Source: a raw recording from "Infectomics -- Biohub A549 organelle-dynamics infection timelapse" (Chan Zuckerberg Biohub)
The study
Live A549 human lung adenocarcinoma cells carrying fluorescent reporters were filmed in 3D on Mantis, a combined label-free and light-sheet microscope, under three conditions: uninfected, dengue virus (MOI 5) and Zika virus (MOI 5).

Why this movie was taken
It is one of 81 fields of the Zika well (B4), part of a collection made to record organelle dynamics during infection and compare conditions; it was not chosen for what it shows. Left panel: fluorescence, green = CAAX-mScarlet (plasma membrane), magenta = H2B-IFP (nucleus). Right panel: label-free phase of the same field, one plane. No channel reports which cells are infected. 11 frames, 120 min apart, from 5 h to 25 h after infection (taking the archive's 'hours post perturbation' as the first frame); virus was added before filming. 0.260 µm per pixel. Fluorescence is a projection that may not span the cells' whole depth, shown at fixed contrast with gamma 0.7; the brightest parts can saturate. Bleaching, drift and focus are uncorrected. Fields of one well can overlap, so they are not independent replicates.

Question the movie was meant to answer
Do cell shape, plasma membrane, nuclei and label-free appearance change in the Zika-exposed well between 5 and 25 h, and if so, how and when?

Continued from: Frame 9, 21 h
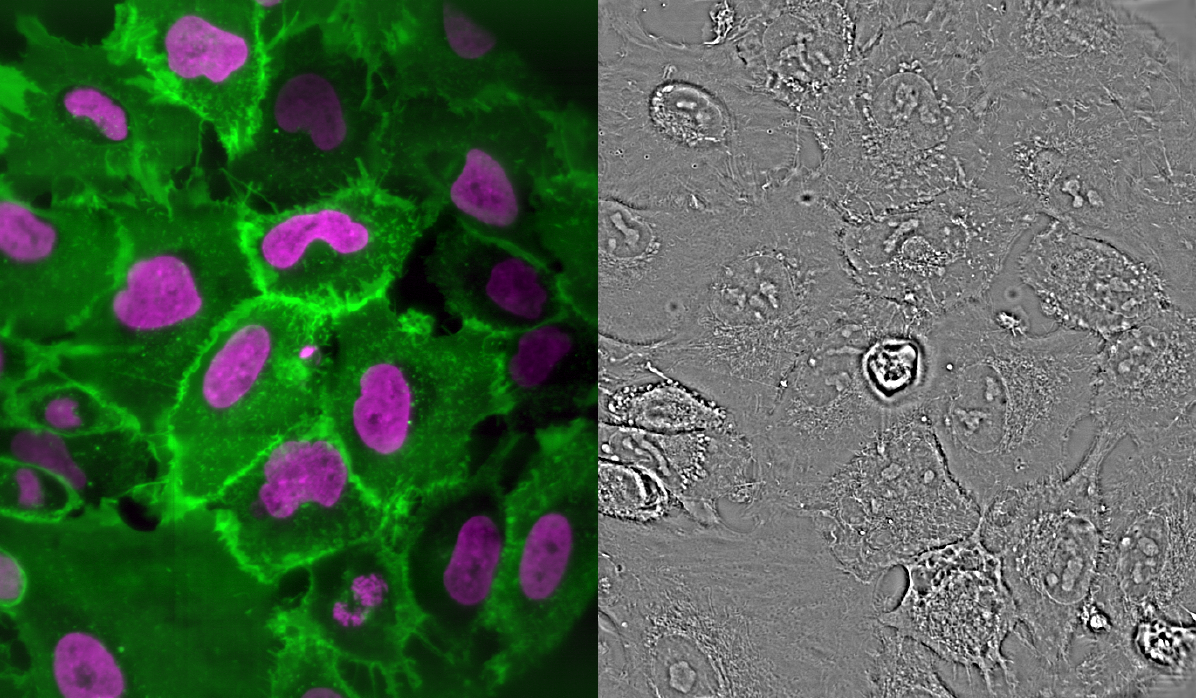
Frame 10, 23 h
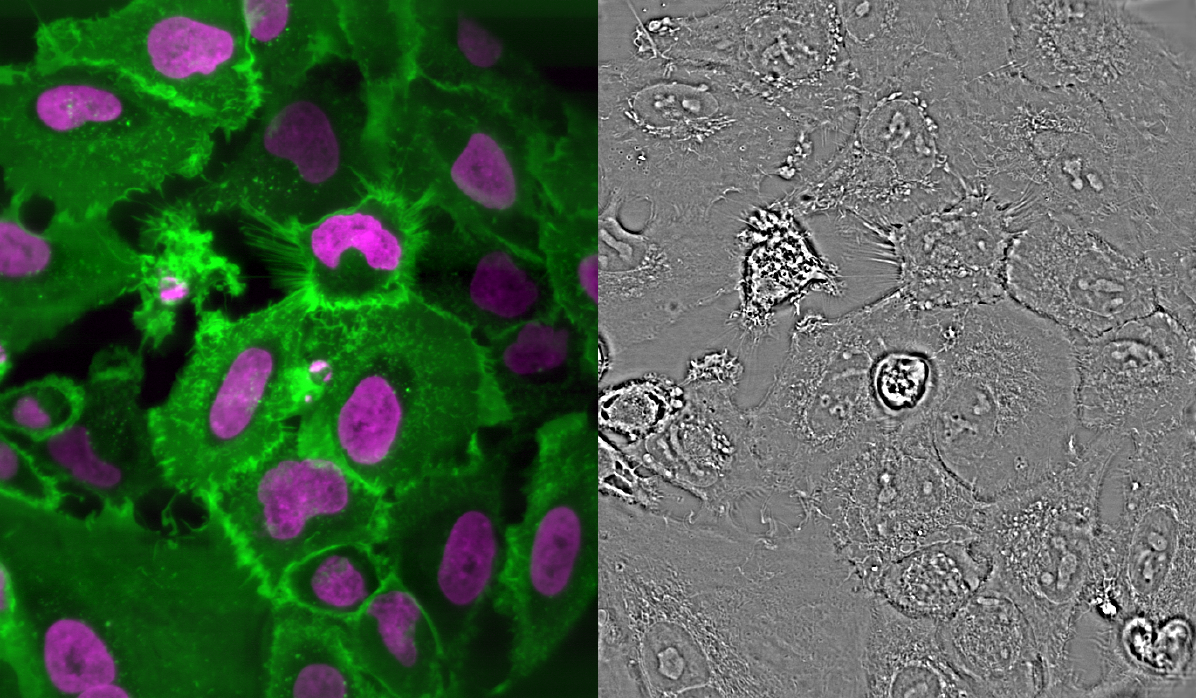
The cell whose nucleus was notched at 13–17 h has died within two hours. At 21 h it was flat and spread with a broad, intact nucleus and nucleoli; in its place is a ragged, CAAX-rich mass around a small, dense H2B remnant, coarse and refractile in phase. This shrinkage and chromatin collapse fit apoptosis, and its loss has opened a wide gap. Its notch had come and gone and was shallow just before death, so the notch did not foretell the collapse, and nothing here ties the death to Zika.

Its right-hand neighbour, the cell with the deep crescent nucleus, has pulled in from the gap, leaving a comb of parallel, probably retraction, fibres. The crescent still wraps a CAAX-poor zone, so a viral compartment remains possible, but contraction could also deepen the bend.

The cell with clumped chromatin at 21 h was probably dividing: two compact cells now lie there, one with a smooth oval nucleus and one with a lopsided, tapering nucleus, both smaller than the parent's. Simple apoptotic fragmentation is therefore unlikely, though the uneven pair hints at an imperfect division. The older central corpse remains uncleared, its H2B now in a shell-like body beside a smaller bead.

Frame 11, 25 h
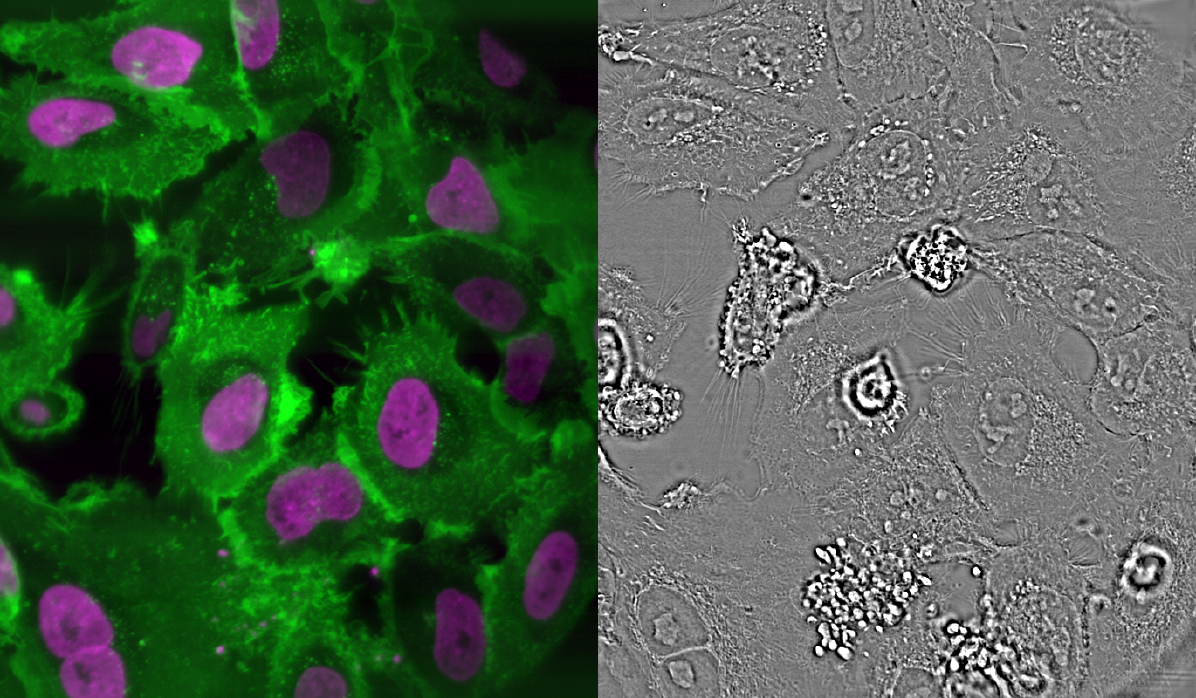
Death has spread to several cells, and the sheet is pulling apart around them. The cell with the deep crescent nucleus has probably died: its nucleus is gone, leaving a rounded, CAAX-rich, refractile body with one small H2B bead and trailing fibres. The crescent fits a viral compartment, but contraction before death could also produce it.

Both presumed daughters from the lower sheet have apparently broken into clusters of refractile vesicles with scattered H2B specks, strongly suggesting apoptosis. The division inferred at 23 h may therefore have been faulty; in Zika-infected neural progenitors, progeny can die after abnormal mitosis (PMC5180086), but that is not shown for this cell.

The ragged corpse's dense H2B is no longer visible. Beside its remains lies a narrow, contracted cell, coarse and refractile in phase, with a dim nucleus. It is probably the flat, dim-nucleated neighbour from the side edge: that cell is gone from its place, and fibres trail back across the gap. Its nucleus now covers about half its earlier area, so it may be failing too. Surviving cells retract on fibres, widening the gaps, yet most nuclei remain smooth.

Strongly refractile bodies now cover about 6% of the field, against under 1% in three uninfected fields at the same hour, while a second Zika field and a dengue field also rise late. Damage is thus probably infection-related, although no marker shows which cells are infected.

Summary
A549 cells form a motile sheet: protrusions spread and join neighbours, while trailing margins retract on fibres. CAAX-mScarlet reports this membrane work, H2B-IFP the chromatin. At 5 h most cells were spread, with smooth nuclei. A gap opened at 7 h, was closing by 9 h, and contacts were tightest at about 13 h, so early loosening was reversible. Two rounded bodies at the side edge at 15 h were probably daughters of a division, seen as paired cells from 17 h.

Damage then accumulated in single cells. A refractile mass appeared in the lower corner at 15 h and was beaded at 17 h. A central cell beaded at 17 h and by 19 h was a refractile sphere with a condensed H2B bead, dead. Chromatin clumped in a lower cell at 21 h; two smaller nuclei, one misshapen, lay there at 23 h, and vesicle clusters with H2B specks at 25 h. The cell whose nucleus was notched at 13–17 h collapsed by 23 h; its right-hand neighbour, whose nucleus bent into a crescent from 19 h, probably died by 25 h. Survivors retracted, reopening gaps, yet most kept intact nuclei. Tracking across 2 h steps is uncertain, so these histories are provisional.

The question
This movie answers partly. Shape, membrane, nuclei and phase appearance do change. From 5 to 15 h the changes are mostly reversible motility, division and contact remodelling. From 17–19 h one or two cells die, and at 23–25 h several show collapse, membrane clumping, refractile bodies and H2B remnants while gaps widen. Strongly refractile material rises from almost none at 13 h to about 6% of the field at 25 h. It reaches about 3% in a second Zika field and 6% in a dengue field, but stays below 1% throughout three uninfected fields, whose sheets keep or tighten their contacts. This makes infection the likeliest cause and argues against phototoxicity alone, although there is one well per condition and the fields are not independent. The effect is not Zika-specific. Wild-type A549 showed little death in a low-dose Zika study over six days (PMC7349056), so dose, virus strain or reporter line may matter. Perinuclear CAAX-poor zones and bent nuclei occur in uninfected cells too and do not identify infection; the H2B dimming between 5 and 7 h is also shared. Without an infection marker no single death can be assigned to virus.

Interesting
1. Cell death may have followed a faulty division: clumped H2B at 21 h, two unequal nuclei at 23 h, vesicles with H2B specks at 25 h. Zika causes abnormal mitoses and death of progeny in neural progenitors (PMC5180086). Confidence is low to moderate here; imaging every 5 minutes with a caspase-3/7 reporter, in infected and control wells, would test it.

2. Coarse refractile granules ring several intact nuclei at 21 and 25 h, looking larger than most at 5 h. They could be lipid droplets, lysosomes or vacuoles. Uninfected cells also carry perinuclear granules, so confidence in a viral effect is low, and focus affects phase. Lipid-droplet and LAMP1 labels with Zika envelope or NS3 staining would distinguish these.

3. The central corpse persists from 19 to 25 h while neighbours stay beneath or around it, suggesting slow clearance or partial engulfment. Persistence is fairly certain, engulfment only a guess. Full-depth 3D imaging with a pH-sensitive corpse label would show whether neighbours internalise it.

